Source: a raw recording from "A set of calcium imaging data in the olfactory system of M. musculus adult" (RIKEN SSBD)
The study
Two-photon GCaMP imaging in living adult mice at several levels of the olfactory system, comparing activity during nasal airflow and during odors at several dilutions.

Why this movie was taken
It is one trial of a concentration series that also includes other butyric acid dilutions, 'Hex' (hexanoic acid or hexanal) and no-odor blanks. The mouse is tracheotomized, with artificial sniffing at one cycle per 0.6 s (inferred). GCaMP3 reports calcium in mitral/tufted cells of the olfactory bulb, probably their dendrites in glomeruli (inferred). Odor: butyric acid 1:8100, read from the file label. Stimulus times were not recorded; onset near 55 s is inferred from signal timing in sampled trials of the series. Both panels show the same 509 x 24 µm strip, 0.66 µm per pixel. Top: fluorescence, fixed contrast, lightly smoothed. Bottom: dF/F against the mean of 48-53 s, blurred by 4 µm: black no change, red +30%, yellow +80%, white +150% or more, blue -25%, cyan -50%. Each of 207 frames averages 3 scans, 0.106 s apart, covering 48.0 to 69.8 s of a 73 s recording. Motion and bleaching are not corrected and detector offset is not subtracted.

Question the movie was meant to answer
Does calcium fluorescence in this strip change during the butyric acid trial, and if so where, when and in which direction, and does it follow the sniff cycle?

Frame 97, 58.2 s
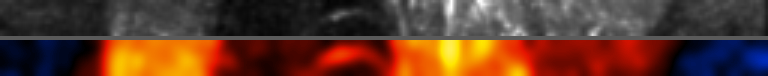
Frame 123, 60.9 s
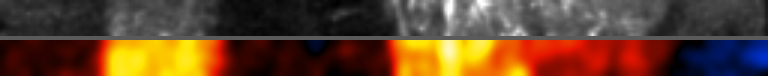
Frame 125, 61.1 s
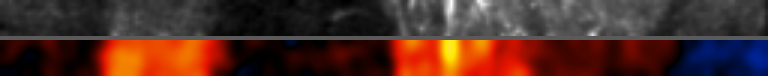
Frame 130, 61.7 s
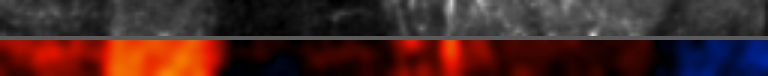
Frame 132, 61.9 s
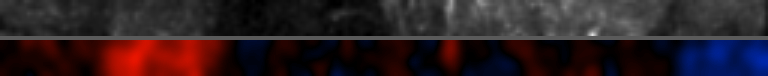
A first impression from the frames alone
Delayed suppression removes the airflow rhythm, not just the mean level. Seen: this territory gives a last airflow-paced rise at about 56.4 s, more than a second after its neighbours are recruited. It then sinks to about -10% and is nearly flat until about 63.4 s, after the excited territories have quietened, and its level and sniff rhythm return together in steps by 64.7 s. Inference: fast local inhibition tied to each neighbouring sniff response should begin sooner and end sooner. A slow process fits better, such as presynaptic reduction of sensory release, sensory neurons silenced by the odor, or slow metabotropic inhibition. Loss of the rhythm also argues that the pre-odor swings were neural rather than tissue motion.

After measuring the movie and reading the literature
Odor silences one glomerulus, with odor-specific delay
While butyric acid strongly excites its neighbours, one patch of mouse olfactory bulb keeps following the airflow for two or three sniffs, then goes dim and nearly loses its sniff rhythm until about two seconds after the neighbours stop; another odor ("Hex") silences the same patch about 1.5 seconds sooner without exciting those neighbours.

Not testable here: no sensory-axon or glutamate signal, drug, odor-arrival trace or repeat trial came with these movies, so the cause below is inference.

In a tracheotomized mouse under artificial sniffing, mitral/tufted dendrites follow each puff of clean air. Butyric acid removes that rhythm from the end territory of the strip, late and for long. Neighbours rise at 55.3-55.4 s, yet this territory gives sniff-paced peaks at 55.7 and 56.4 s and a stunted one at 56.9 s. It falls halfway by 57.4 s, and its 1.667 Hz amplitude drops from 8-9% to about 1%, near the 0.5-0.9% noise. Neighbours fall by 60.8-61.7 s; level and rhythm return here over 63.4-64.8 s. Depth is about -9% in the dF/F panel and -16% in linearised gray, so its size depends on display offset.

Sideways motion is at most 0.1 px; a very small axial shift is not strictly excluded. Frame averaging is too short to erase a 0.6 s rhythm, and the blank keeps it throughout.

The other movies change the interpretation. Silencing occurs in 4 of 4 odor trials and not in the blank. It is late in 2 of 2 butyric acid trials (half-fall 57.3-57.4 s) and early in 2 of 2 Hex trials (55.6-56.0 s), whatever criterion is used. In Hex trials the neighbours that butyric acid excites are not strongly excited at onset. A shared transient at 61.4 s suggests a common odor clock, but Hex arrival was not measured. Visible neighbours are therefore unnecessary, which supports rejecting fast local inhibition; but the territory is not inherently slow to be suppressed, so a slow mechanism is not required.

Against a clean delay: butyric acid already shrinks the cycles before the main fall, clearly at 1:2700 (5.8 against 10.3%). Against full abolition: Hex 1:300 leaves a 3% rhythm, at the neighbour's phase, so probably bleed-through. Hex also dims adjoining territories slightly.

The best explanation is loss of excitatory drive, from silenced sensory neurons or reduced glutamate release. Suppressed mitral/tufted calcium usually accompanies reduced glutamate, and airflow rhythm is attributed to sensory-neuron mechanosensitivity. Inhibition from glomeruli outside the strip remains a serious rival. Suppression outlasting the neighbours may also be slow odor clearance.

Suppression of mitral/tufted glomeruli and airflow rhythm are both known; PMC8059884 is nearest. What may be new is the odor-specific latency of silencing in one territory, in one mouse with one trial per condition. The source paper could not be read, and its Figure 6 or S6 may plot this trial.

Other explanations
1. Interglomerular inhibition from glomeruli outside the 24 um strip, postsynaptic or on external tufted cells: about 30%. For: different odors recruit different sources with different delays; adjoining territories dip slightly with Hex. Against: none measurable here; not excluded.
2. Fast local inhibition locked to the excited neighbours in the strip: about 5%. Against: with butyrate (2 of 2) neighbours rise at 55.2-55.4 s while R cycles for 2-3 sniffs and R recovers 3 s or more after they drop out; with Hex (2 of 2) R is silenced without them.
3. Slow presynaptic GABA-B/D2 or metabotropic inhibition: part of the loss-of-drive class, perhaps 15-20% on its own. For: late and outlasting with butyrate. Against as a requirement: Hex half-fall comes within about 0.3-0.7 s of the time when butyrate excites neighbours. Outlasting could equally be odor clearing slowly.
4. Motion, focus, bleaching, display scaling or averaging: under 5%. The blank is negative, shift is 0.1 px or less in this trial, the signal recovers, timing is odor-specific. The reversible contrast loss is what dimming of active structures would also give, but a tiny axial shift is not strictly excluded. Butyrate 1:2700 has a 0.15-0.4 px drift that does not reverse when the signal returns. Averaging 3 scans (0.106 s) cannot remove a 0.6 s rhythm that it shows before and after and in the blank.
5. Neighbour light masking an earlier fall in butyrate: 10%, for the delay only. Border pixels rise (+11.6 units when the neighbour rises +76.7) but R does not (-1.1) at 55.2-55.6 s, and R's cycles survive bleed subtraction.
6. Different odor arrival times explaining the odor difference: about 15%, for the Hex comparison. Butyrate arrives by 55.2-55.4 s because it excites neighbours, so the within-trial delay stands; Hex arrival itself has no independent marker except the shared 61.4 s transient.

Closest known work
Nearest opened: PMC8059884: suppressive M/T calcium responses in vivo nearly always accompany reduced glutamate, and suppression varies with odor. Same: odor-evoked M/T glomerular suppression. Left as possibly new: silencing of the clean-air rhythm after several sniffs for one odor and at once for another in the same territory; not seen in the passages read.
PMC3027679 (opened): rat M/T units follow clean nasal airflow, attributed to ORN mechanosensitivity. Differs: no glomerular imaging.
PMC7378796 (opened): sniff-locking of OSNs and M/T cells. Differs: not about delayed odor silencing in passages read.
PMC7335155 (opened): antagonism at OSN axon terminals and cell bodies. Differs: mixtures.
PMC11908152 (opened): M/T glomeruli suppressed with rising concentration, attributed to interglomerular inhibition. Differs: no artificial-sniff rhythm readout in passages read.
PMC3610170 (opened): M/T glomerular odor dynamics in anesthetized and awake mice; the passages returned did not address suppression.
PMC6474342 (Economo 2016): tried, not in the open collection. Inagaki et al. 2020 (OSN inhibition in vivo, Imai lab): seen only as a citation in PMC7335155, not read.

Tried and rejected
Lateral motion with imposed-shift control; clipping and duplicates; bleed-through; sub-bands; blank; onset threshold and half-region robustness. Concentration dependence of delay: butyrate 3x stronger starts only 0.1-0.4 s sooner depending on criterion, Hex runs the other way by 0.3 s, so not established. "Equally quick fall for both odors" (my first draft) narrowed: Hex 1:300 is faster, 0.31 s against 0.53-0.57 s in the other three. Post-recovery overshoot (+8.7% at 67-69.8 s) not claimed; the blank also drifts to about +5%. Flattening is not unique to R: the excited x 395-525 territory ends dim (-14 to -22%) with little rhythm after the odor (1.6-3.1 against 7-9), but there it follows excitation.

